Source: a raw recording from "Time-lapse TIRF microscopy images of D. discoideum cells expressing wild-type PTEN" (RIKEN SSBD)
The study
Single-molecule imaging of PTEN, a PI(3,4,5)P3 phosphatase that shuttles between cytoplasm and plasma membrane, in Dictyostelium discoideum. The set has one field each of wild-type PTEN and mutants PTEN1 to PTEN7, with progressively less positive charge in the C2 domain's c-alpha-2 helix, plus one 8-frame close-up.

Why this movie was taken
It is the PTEN4 member of that series. TIRF shows the glass-facing membrane of living cells starved for 4 h (cAMP pulses in the last 3 h) under agarose. Grey is tetramethylrhodamine on PTEN4-Halo; small spots within a cell are labelled molecules at the membrane. A spot can vanish by unbinding, blinking or bleaching; spots outside cells are probably dye or debris. Single panel, 234 consecutive frames at 30 per second, 2.20 to 9.97 s of the recording; earlier frames with a fading glow are omitted, and a trace may remain. No stimulus, drug or gradient is recorded. The listed 0.033 µm per pixel is unverified, perhaps twofold too small. Frames are smoothed and background-subtracted, without bleaching correction; brightness cannot be compared between movies. The bright top band and dark left margin are probably artefacts.

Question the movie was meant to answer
Where do PTEN4 molecules appear on the membrane, how long do they stay, and do they move?

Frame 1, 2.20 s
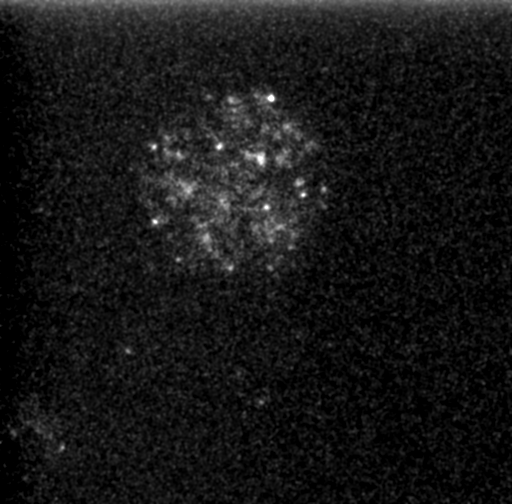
PTEN is the enzyme that removes the 3-phosphate from PI(3,4,5)P3, returning it to PI(4,5)P2, and it can do so only while bound to the inner face of the plasma membrane. In other work on migrating Dictyostelium, PI3K makes PIP3 at the front while PTEN is enriched at the sides and rear, so brief, repeated docking from the cytoplasm helps set polarity. Docking draws on the N-terminal PI(4,5)P2-binding motif and the C2 domain, whose basic residues are thought to attract acidic lipids. PTEN4 has lost part of the positive charge in the c-alpha-2 helix, so the movie asks whether that changes where molecules land, how long they stay and how they diffuse.

Now one roughly round cell presses its ventral membrane against the glass, and roughly a dozen compact PTEN4 spots are scattered across it, several near the rim. PTEN4 can therefore still reach the membrane. No side is clearly favoured, so this footprint shows no obvious front or rear. Hazier patches between the spots may be fast-moving or cytoplasmic PTEN4 close to the membrane, crowded molecules, or autofluorescence. A fainter patch at the lower-left edge is probably a second cell. Residence and movement cannot be judged from one frame.

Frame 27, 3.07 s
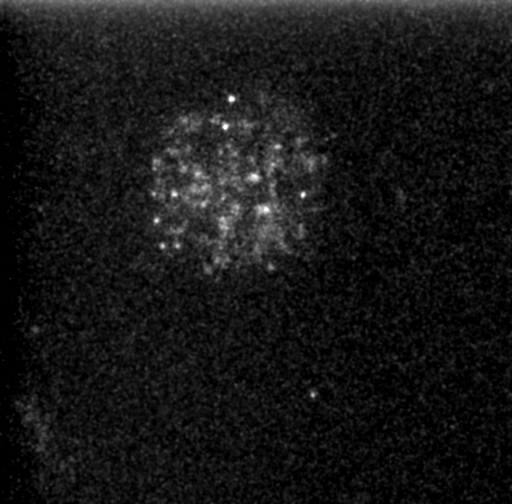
PTEN4 at the ventral membrane sorts into two behaviours: most spots turn over within a few tenths of a second, while a few stay put. The brightest spot at the top rim disappears almost at once, and another on the upper left rim lasts about 0.3 s. New spots keep lighting up, as expected if molecules dock from the cytoplasm and leave again, although blinking, bleaching or diffusion out of the site could also end a spot.

By contrast, one spot on the left rim, one on the right rim and one in the interior hold almost the same positions throughout 0.9 s. A protein held only by fluid lipids should wander visibly in that time, so these are probably PTEN4 anchored to something stable, or labelled material stuck to the glass. A top-rim site also recurs and ends brighter, perhaps through repeated docking.

The footprint stays round, and landings still show no preferred side.

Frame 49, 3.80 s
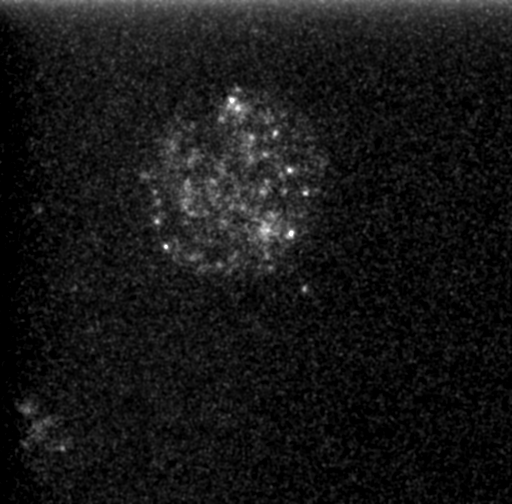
PTEN4's two behaviours now also separate in space: turnover is fast across the middle of the ventral membrane, while the steadiest spots sit mostly near its rim. Interior spots are replaced by others elsewhere within about 0.1 to 0.2 s, with few obvious tracks, which fits short docking, though fast diffusion or dye blinking could look similar. The brightest signal of the interval, right of centre, flares at 3.50 s and has collapsed 0.03 s later, perhaps several molecules overlapping for one frame.

The top-rim spot, two on the left and lower-left rim, and one on the right rim all persist for the full 0.73 s, joined by another just inside the right rim from 3.13 s. They shift little, so the top-rim site now looks more like one long-lived object than the repeated docking I suggested. These could be PTEN4 held by cortex-linked structures, but glass-bound label remains plausible: an off-cell spot below the cell fades and returns at the same place.

A hazy cluster gathers beside the top-rim spot near the end, possibly local crowding or a small change in membrane contact; it is too brief to call polarity.

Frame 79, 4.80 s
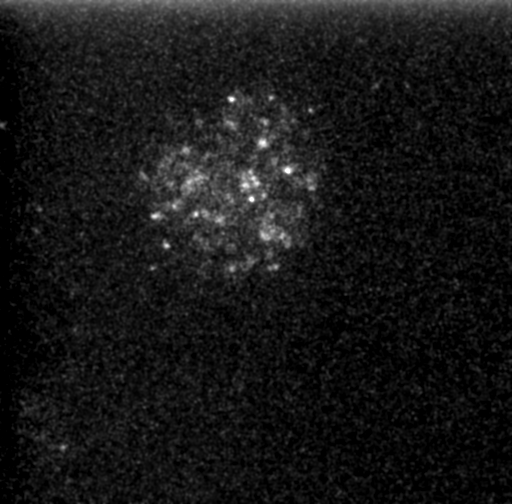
PTEN4 keeps exchanging rapidly across the ventral membrane while a small, nearly immobile set remains. Most interior spots cannot be matched from one sampled frame to the next, 0.17 s apart, consistent with short docking, though fast diffusion or blinking could contribute.

The top-rim, left-rim and lower-left-rim spots are present throughout, as is one just inside the right rim. The top-rim and left-rim sites have now been occupied since 2.20 s, about 2.6 s, and the lower-left one for about 1.9 s. The top-rim spot stays fixed, but the left-rim spot creeps by about 0.15 µm, or twice that if the pixel size is underestimated. That is far too little for free diffusion in lipid, yet unexpected for label stuck to glass, so PTEN4 held by something slow in the cell is more likely there. Another right-rim spot shifts slightly inward and is lost after 4.37 s, so not every rim spot is permanent.

The crowding beside the top-rim spot has gone by 3.97 s, making a lasting polarity domain there unlikely. A hazy patch at the lower right of the footprint persists instead, perhaps reflecting closer membrane contact or autofluorescence. The cell still shows no clear front or rear.

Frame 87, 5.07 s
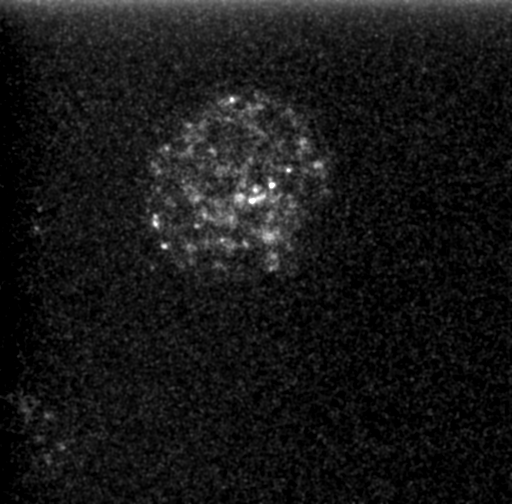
PTEN4 keeps cycling on and off the ventral membrane, but its stable sites are not confined to the rim. A compact spot near the middle of the cell holds one position throughout this 0.27 s, as does the spot just inside the right rim, which weakens my earlier split between a fast interior and a steady edge. The top and left rim sites have now lasted about 2.9 s and the lower-left one about 2.2 s, so some form of holding remains likelier than free diffusion in lipid.

Around these sites turnover is quick: a bright spot in the upper right is visible only at 4.83 s, and another, right of the central site, appears by 5.00 s and remains. By 5.07 s several signals crowd beside the central spot, and the left-rim spot lengthens into two, probably new arrivals next to old ones.

The upper-left edge stays sparser than the rest of the footprint, at roughly three quarters of the average signal, apart from a few new spots from 5.03 s. Landing noise or looser membrane contact could explain this, and 0.27 s is too short to call it a PTEN-poor front.

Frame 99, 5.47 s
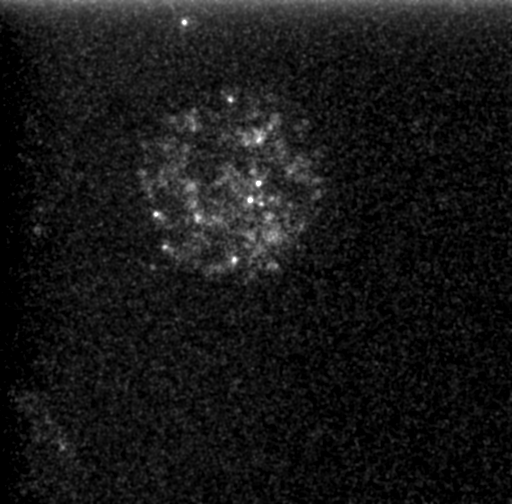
PTEN4 continues its rapid exchange at the ventral membrane, and fixed sites here are both lost and gained. The spot just inside the right rim, first seen at 3.13 s, is last seen at 5.13 s, a stay of 2 s. The spot between it and the central site also goes. From 5.20 s a bright signal appears just above the central spot and then stays still, so it is either a new arrival or one short jump followed by capture. The central spot has now held for about 0.7 s, the top and left rim sites for about 3.3 s and the lower-left one for about 2.6 s, while an interior spot at 5.13 and 5.20 s is gone by 5.27 s.

The crowding around the centre thins and the left-rim pair becomes one spot again, consistent with short-lived neighbours leaving or going dark.

Outside the cell, a bright spot appears above it at 5.40 s and is still at the same place at 5.47 s. Label can therefore stick, at least briefly, where there is no visible cell, so a still spot of this length is not by itself evidence of anchored PTEN4. No polarity has emerged.

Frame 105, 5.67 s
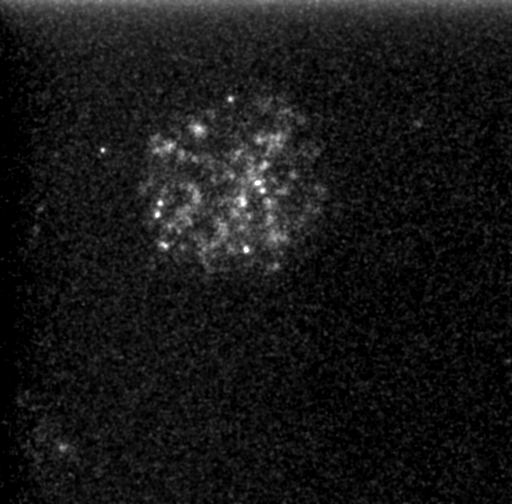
PTEN4 keeps exchanging at the ventral membrane, and another fixed site is lost while the rim sites hold. Of the two still spots near the cell's centre, the upper persists; the lower, the original central spot, dims at 5.50 s and is gone by 5.57 s after about 0.8 s, so PTEN4 there unbound, moved away or its dye went dark. The signal beside it from 5.63 s is offset, so is probably a separate arrival.

The top and left rim sites reach about 3.5 s and the lower-left one about 2.8 s. At the left rim, one neighbour shows only at 5.57 and 5.60 s, while another, visible from 5.60 s, keeps its place through 5.67 s. Repeated arrivals here could mean a local binding or trapping site, or chance.

The off-cell spot above the cell fades at 5.53 s and is gone by 5.57 s, so it lasted under 0.2 s. Another appears left of the cell at 5.63 s. Such short off-cell sticking does not readily explain sites lasting seconds, though more firmly stuck label could. No polarity emerges.

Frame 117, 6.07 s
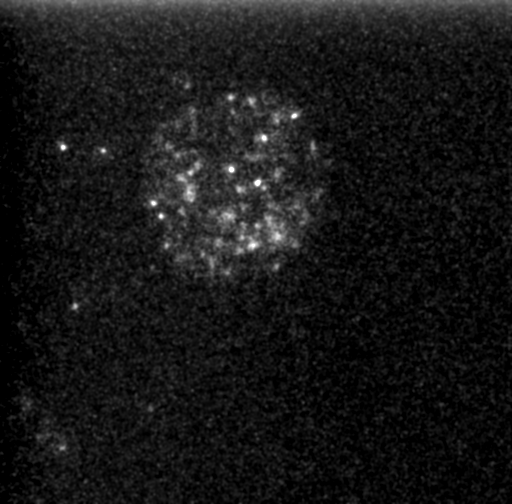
PTEN4 goes on exchanging quickly at the ventral membrane while its small still population gains members inside the cell. A spot up and left of the central one appears at 5.80 s, shifts slightly, then holds from 5.87 s, perhaps a brief move followed by capture, or two separate dockings. Another, toward the upper right, lights up at 5.93 s and is still near that site at 6.07 s. The remaining central spot, the upper of the earlier pair, has now held for about 0.9 s, but the neighbour first seen at 5.63 s is gone by 5.93 s.

The top and left rim sites reach about 3.9 s and the lower-left one about 3.2 s. The left-rim neighbour disappears by 5.87 s; the one seen at 6.07 s sits farther out, favouring a fresh arrival over return to the same binding point.

The left-rim spot itself moves inward by about 0.15 µm at the listed pixel size, while the off-cell spot left of the cell, in view since 5.63 s, does not measurably move. Label on glass should behave like the latter, so the left-rim site is more likely PTEN4 held by a slow structure of the cell. Landings show no stable polarity.

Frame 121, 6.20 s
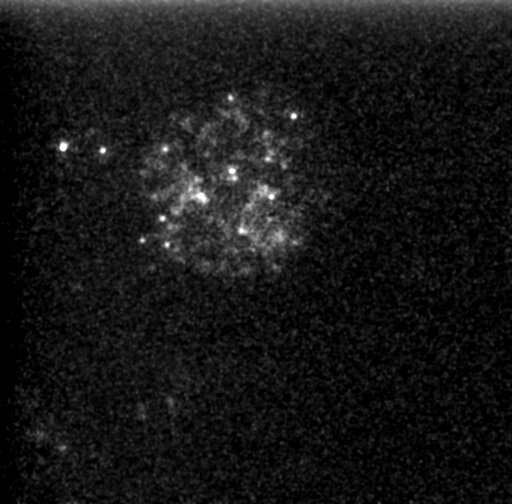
PTEN4 exchange at the ventral membrane now ends a well-held interior site. The central spot, about 1.0 s old, is last seen at 6.17 s; by 6.20 s only haze remains there, so this molecule unbound, moved or its dye went dark. Its neighbour, new at 6.10 s, remains, as does the older still spot up and left of it. Another, near the upper-left edge, lights up at 6.10 s and barely shifts, while the left-rim neighbour is gone by then.

Left of centre, several signals gather from 6.14 s into a bright, elongated patch that changes shape between frames. This suggests neighbouring PTEN4 molecules arriving or moving locally, perhaps on a temporarily closer patch of membrane, and is too brief to call polarity.

The top and left rim sites reach about 4.0 s and the lower-left one about 3.3 s; a bright new spot appears just outside the last at 6.14 s, at or beyond the cell edge. The two off-cell spots to the left also hold position, and the outer one brightens by 6.20 s. Immobility or brightening alone therefore cannot identify PTEN4 anchoring or recruitment.

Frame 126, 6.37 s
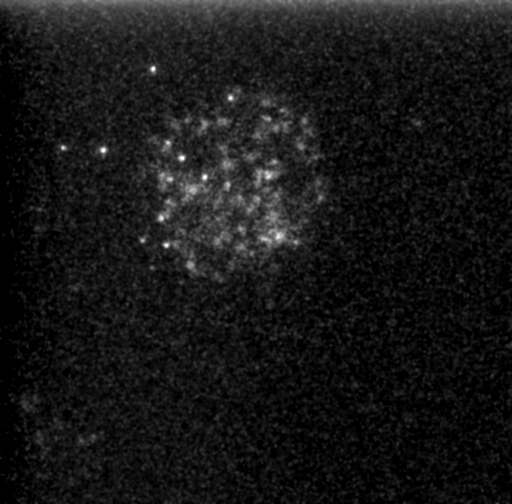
PTEN4 turns over its compact interior population almost completely here. The still spot up and left of the former central site, present since 5.80 s, dims at 6.27 s and is gone by 6.30 s; its newer neighbour and the upper-left-edge spot are also lost by then, and the upper-right spot by 6.34 s. Near-simultaneous losses at separate sites could be chance among short dockings, though blinking remains possible. Bleaching should rarely end such brief visits: immobilised TMR bleached at only about 0.1 per second in similar TIRF work (PMC6203803).

New molecules replace them: one left of centre holds from 6.30 to 6.37 s. Beside a persistent lower-left-edge spot, one signal joins at 6.27 s and another at 6.30 s, but both are gone by 6.34 s, favouring brief arrivals over lasting clustering.

The right margin, which thinned at 6.20 to 6.24 s, refills by 6.34 s to about its position at 6.07 s, so this is fluctuating PTEN4 or membrane contact, not growth of the cell edge.

The top and left rim sites reach about 4.2 s and the lower-left one about 3.5 s. Off the cell, the outer left spot abruptly dims without moving, as when one of several dyes goes dark, and another sticks above from 6.30 s.

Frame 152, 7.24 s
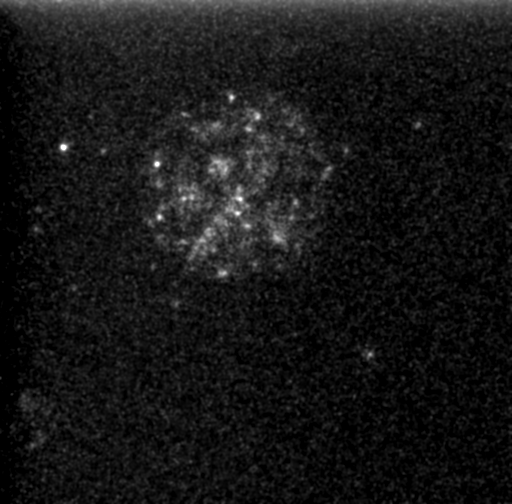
PTEN4 keeps exchanging across the ventral membrane, and the set of long-held rim sites shrinks. The top-rim and left-rim sites reach about 5.0 s with little displacement. Of the two neighbouring spots at the lower-left edge, the inner, the old rim site, is last seen at 6.54 s after about 3.6 s, and the outer is gone by 6.97 s after about 0.8 s, through release or dye loss. Three bright interior spots at 6.94 s are gone 0.16 s later, consistent with short docking.

PTEN4 also redistributes briefly as a population: at 6.50 s it is dense in a band across the lower half and sparse through the middle right, but the cell evens out by 6.67 s. At 7.04 s a diagonal streak crosses the upper half of the footprint for a single frame, and at 7.24 s another runs from the lower edge to the centre. Such brief lines may be chance alignment or fast molecules, less likely a membrane ridge. Neither establishes polarity. The lower-right haze persists, favouring a local contact difference or autofluorescence.

Off the cell, the outer left spot brightens, dims and brightens again in place, so dye blinking, not only bleaching, can interrupt apparent residence.

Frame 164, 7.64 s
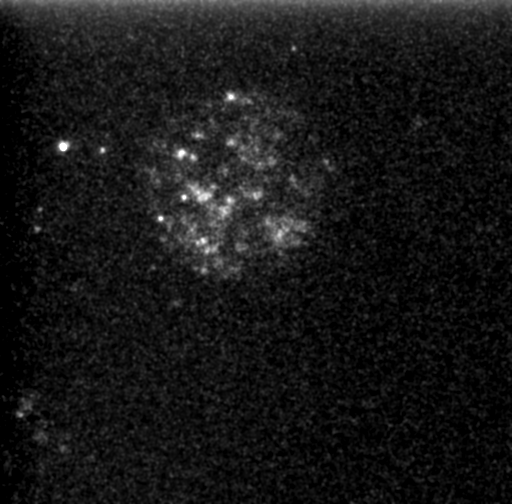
PTEN4 keeps exchanging quickly at the ventral membrane, while both the top-rim and the left-rim sites keep signal that has been there since the start at 2.20 s. Each has now lasted about 5.4 s with hardly any movement here. A brighter spot higher on the left edge, present only since 7.20 s, fades at 7.30 s; two signals appear nearby but inward, so they are probably separate arrivals. Short and long stays can therefore occur side by side along one stretch of rim.

The streak at 7.24 s vanishes by 7.30 s, which weakens the case for a lasting membrane ridge. Four spots line up near the centre at 7.37 s, but only the lowest lasts, at one place from 7.30 to 7.57 s, so the alignment may be chance. Another, left of centre, holds from 7.47 to 7.64 s, suggesting docking with little diffusion.

The lower-right patch becomes denser from 7.44 s, with its grain changing between frames. That favours mobile PTEN4 over fixed autofluorescence alone, perhaps where membrane contact is closer. It does not establish polarity.

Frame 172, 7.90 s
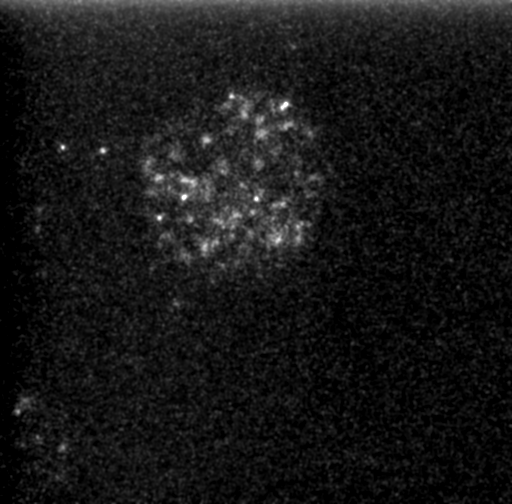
PTEN4 keeps cycling quickly on the ventral membrane while a few sites stay fixed. Bright spots right of centre at 7.67 and 7.80 s occupy different places and are each missing from the next sampled frame, as expected for short docking, though fast diffusion or blinking could do the same. A right-rim spot is gone by 7.77 s.

In contrast, the left-rim site and the spot left of centre hold their positions throughout these 0.26 s. The left-rim and top-rim sites both reach about 5.7 s, the latter dimmer than at 7.64 s, perhaps because some of its dyes have gone dark.

From 7.80 s a bright spot lights up at the upper-right rim and lengthens in place by 7.87 s, probably two molecules side by side or slight local movement. Nearby membrane also gains signal, but 0.1 s is too short to call it a new front or rear. The lower-right patch persists with changing grain, again favouring mobile PTEN4.

Off the cell, the outer left spot drops sharply by 7.74 s without moving, so a dimming site need not mean unbinding.

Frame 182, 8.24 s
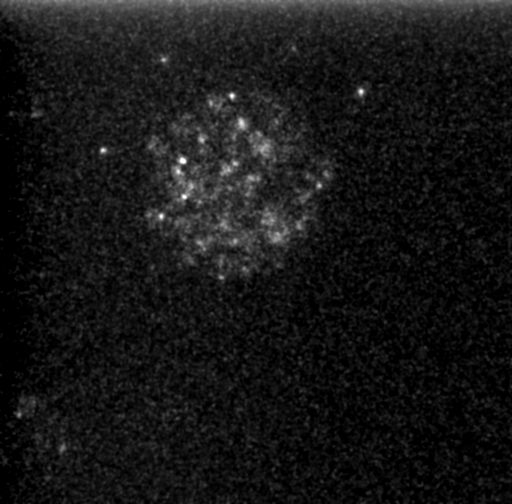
PTEN4 keeps exchanging at the ventral membrane, but one interior molecule can now be followed for several frames. Right of centre, a spot stays almost in place from 8.00 to 8.14 s with a slight drift, then weakens, consistent with docking for at least 0.14 s and slow local movement. Spots near there at 7.90 and 7.97 s could be the same molecule moving faster, or separate dockings.

The upper-right-rim pair is gone by 7.97 s and that edge soon thins, so its brief gain was not a new front or rear. Beside the left-of-centre spot, PTEN4 gathers into a dense patch from 7.97 to 8.17 s whose grain keeps changing, then thins by 8.24 s; this suggests mobile molecules on temporarily closer membrane more than a stable cluster.

The left-of-centre spot has held for about 0.8 s, dimmer at the end, and the top-rim and left-rim sites for about 6.0 s. The left-rim site creeps by a few hundredths of a micrometre, whereas the off-cell inner spot stays exactly in place, again more like slow holding by the cell than glass. Off the cell, the outer left spot is gone by 7.97 s.

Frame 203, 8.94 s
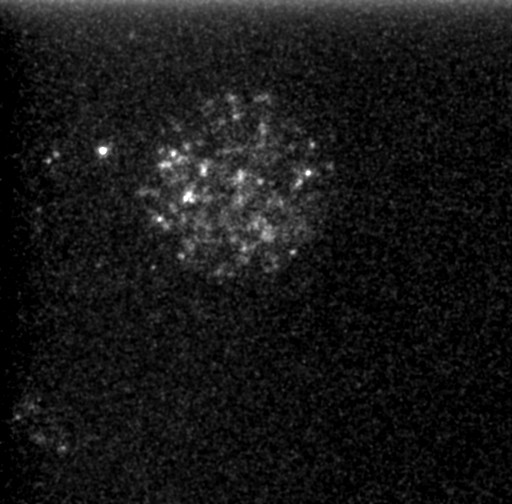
PTEN4 keeps exchanging at the ventral membrane, but several molecules here combine residence of a few tenths of a second with almost no movement. A new spot farther up and out on the left rim holds from 8.37 to 8.90 s and is gone by 8.97 s, a stay of about 0.5 s. An upper-left interior spot appears at 8.40 s and has weakened by 8.94 s. A neighbour of the latter, seen at 8.60 and 8.70 s, shifts only slightly before vanishing, whereas the bright spot just above the left-of-centre site at 8.24 s is already gone by 8.34 s.

The left-of-centre site flickers but never disappears, reaching about 1.5 s, which suits one held molecule or quick rebinding. The older left-rim site holds at about 6.7 s. The top-rim signal falls to roughly half within one frame after 8.57 s and stays dim, as when one of two molecules or dyes is lost; a brighter signal at 8.80 s lies inward, probably a separate arrival.

Off the cell, the inner left spot brightens in place by 8.60 s, so brightening still cannot prove recruitment. No lasting polarity emerges.

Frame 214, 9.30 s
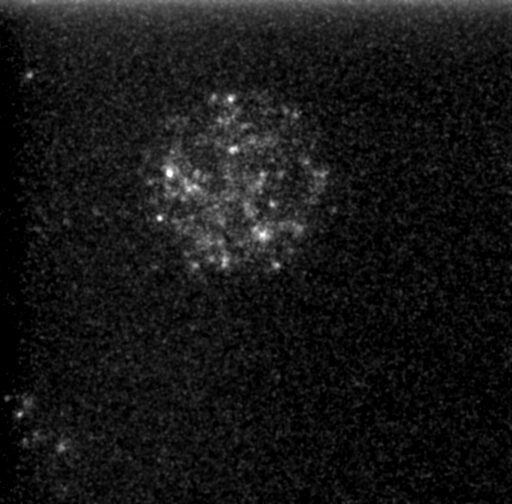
PTEN4 keeps turning over at the ventral membrane, and several sites of very different lifetime end in this interval. The right-rim spot holds its place from 8.94 to 9.07 s, dims and is gone by 9.14 s, while a short row of spots right of centre at 9.14 s has mostly dispersed 0.03 s later. The left-of-centre site, about 1.6 s old, can no longer be picked out by 9.07 s. PTEN4 crowds just above it from 9.14 s and changes shape frame by frame, suggesting mobile neighbours rather than a stable cluster.

The left-rim site, about 7.1 s old, stays put. The top-rim site, dim since 8.60 s, brightens again from 9.10 s at nearly the same place, so it was reoccupied or a dark dye recovered. The lower-right patch also persists, sharpening to a bright spot by 9.30 s, probably a new docking within it.

Off the cell, the inner left spot dims at 9.24 s and is gone by 9.30 s after about 3.6 s in one place. Stuck label can thus match the lifetime of many still spots, and its loss need not involve membrane unbinding, but it never shifted measurably, whereas the left-rim site has.

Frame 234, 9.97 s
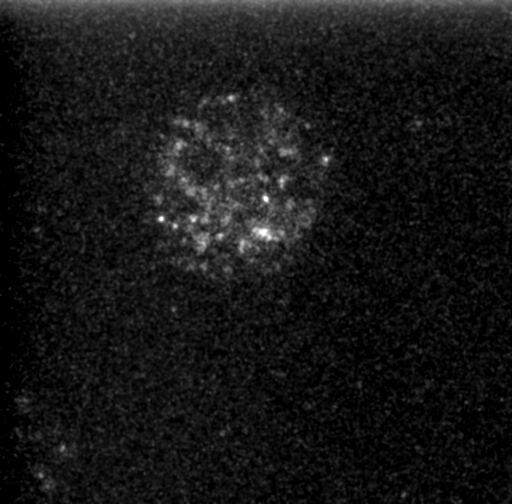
PTEN4 keeps both behaviours to the end of the recording: rapid exchange over most of the ventral membrane and a few nearly fixed sites. Two bright spots right of centre at 9.40 s are gone by 9.54 s, whereas an upper interior spot holds from 9.67 to 9.87 s before vanishing. A right-rim pair appears by 9.64 s and barely moves; its inner member is lost by 9.90 s, so neighbouring molecules unbind or go dark independently.

The left-rim site reaches about 7.8 s, the whole recording, with a neighbour beside it from 9.80 s, and the top-rim signal also persists. From about 9.5 s the right side of the footprint shows PTEN4 roughly 0.2 µm farther out than before, a small spread or closer contact of the membrane there. The bright core of the lower-right patch stays put for 0.67 s while its outline changes, so it is longer-lived than the single new docking I suggested, probably a site with repeated arrivals or several molecules.

The PTEN4-sparse area at upper left is too recent to call a front. Overall, this mutant still reaches the membrane, mostly briefly and without lasting polarity, but whether its lost charge alters residence requires wild-type comparison.

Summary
PTEN must dock on the inner face of the plasma membrane to dephosphorylate PI(3,4,5)P3, so landing and release set where it can act. From 2.20 to 9.97 s, PTEN4 keeps appearing across a nearly round ventral membrane whose area hardly changes, and fresh spots still light up at the end, presumably supplied from the cytoplasm. Most spots vanish within about 0.03 to 0.3 s; only about 2% can be followed for 0.33 s or more. A minority stay nearly fixed for longer: two neighbouring central spots for about 0.8 and 1.0 s (lost by 5.57 and 6.20 s), a lower-left-rim site for about 3.6 s (to 6.54 s), and top-rim and left-rim sites from start to finish, the top one dim from 8.60 to 9.10 s. Crowded patches form and disperse, for example left of centre at 6.14 to 6.20 s, while a lower-right patch stays 1.3 to 1.6 times brighter than the cell average throughout. No lasting front or rear appears. Label stuck outside the cell persists for up to about 3.6 s without moving, so long residence alone is not proof of membrane anchoring.

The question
The movie answers this partly. Location is clearest: PTEN4 appears across the whole visible ventral membrane, at rim and interior, with no stable favoured side (2.20, 5.07, 6.20, 7.90 and 9.97 s). Residence is mostly brief, as when interior spots at 6.94 s are gone by 7.10 s. Immobilised TMR bleached at about 0.1 per second in similar TIRF work (PMC6203803), so bleaching should end few such visits, but blinking and fast diffusion can. With the same tracking, the mean spot duration is about 0.4 s in the wild-type movie, 0.27 s for PTEN1, 0.07 s for PTEN4 and 0.05 s for PTEN7, and about 20 to 26% of wild-type tracks last 0.33 s. This fits lost C2 charge shortening residence, but it is one cell per protein, with different contrast and crowding. Movement is weakest: traceable spots barely shift (8.00 to 8.14 s drifts slightly), yet fast molecules blur or escape matching, so slow ones are over-represented.

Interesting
1. Some rim sites creep with the cell. The left-rim site wanders by about 0.2 µm over the recording (twice that if the pixel size is underestimated), whereas bright off-cell spots stay within about 0.01 µm. It is therefore probably PTEN4 held by a slow structure, or label stuck to the cell, more than label on glass; moderate confidence for this site, lower for the stiller top-rim site and for a spot in the probable second cell that blinks in one place. Imaging Halo dye without PTEN, with a cortical or adhesion marker, would test it.

2. The lower-right patch persists while its grain changes. PTEN4 may be exchanging on closer membrane or in a lipid-enriched region; moderate confidence in persistence, low in cause. A membrane dye would report contact, and a PI(4,5)P2 sensor lipid.

3. The cell stays round and unpolarised after 4 h of starvation. PTEN4 might support polarity poorly, but the PTEN1 cell is also mostly round despite much longer residence, so this cell may simply be resting; low confidence. In other work, human PTEN, which binds this membrane more weakly, restored polarity to pten-null cells only partly (PMC6203803). Imaging many wild-type and PTEN4 cells for minutes with a PIP3 sensor, in a pten-null background, would separate these.

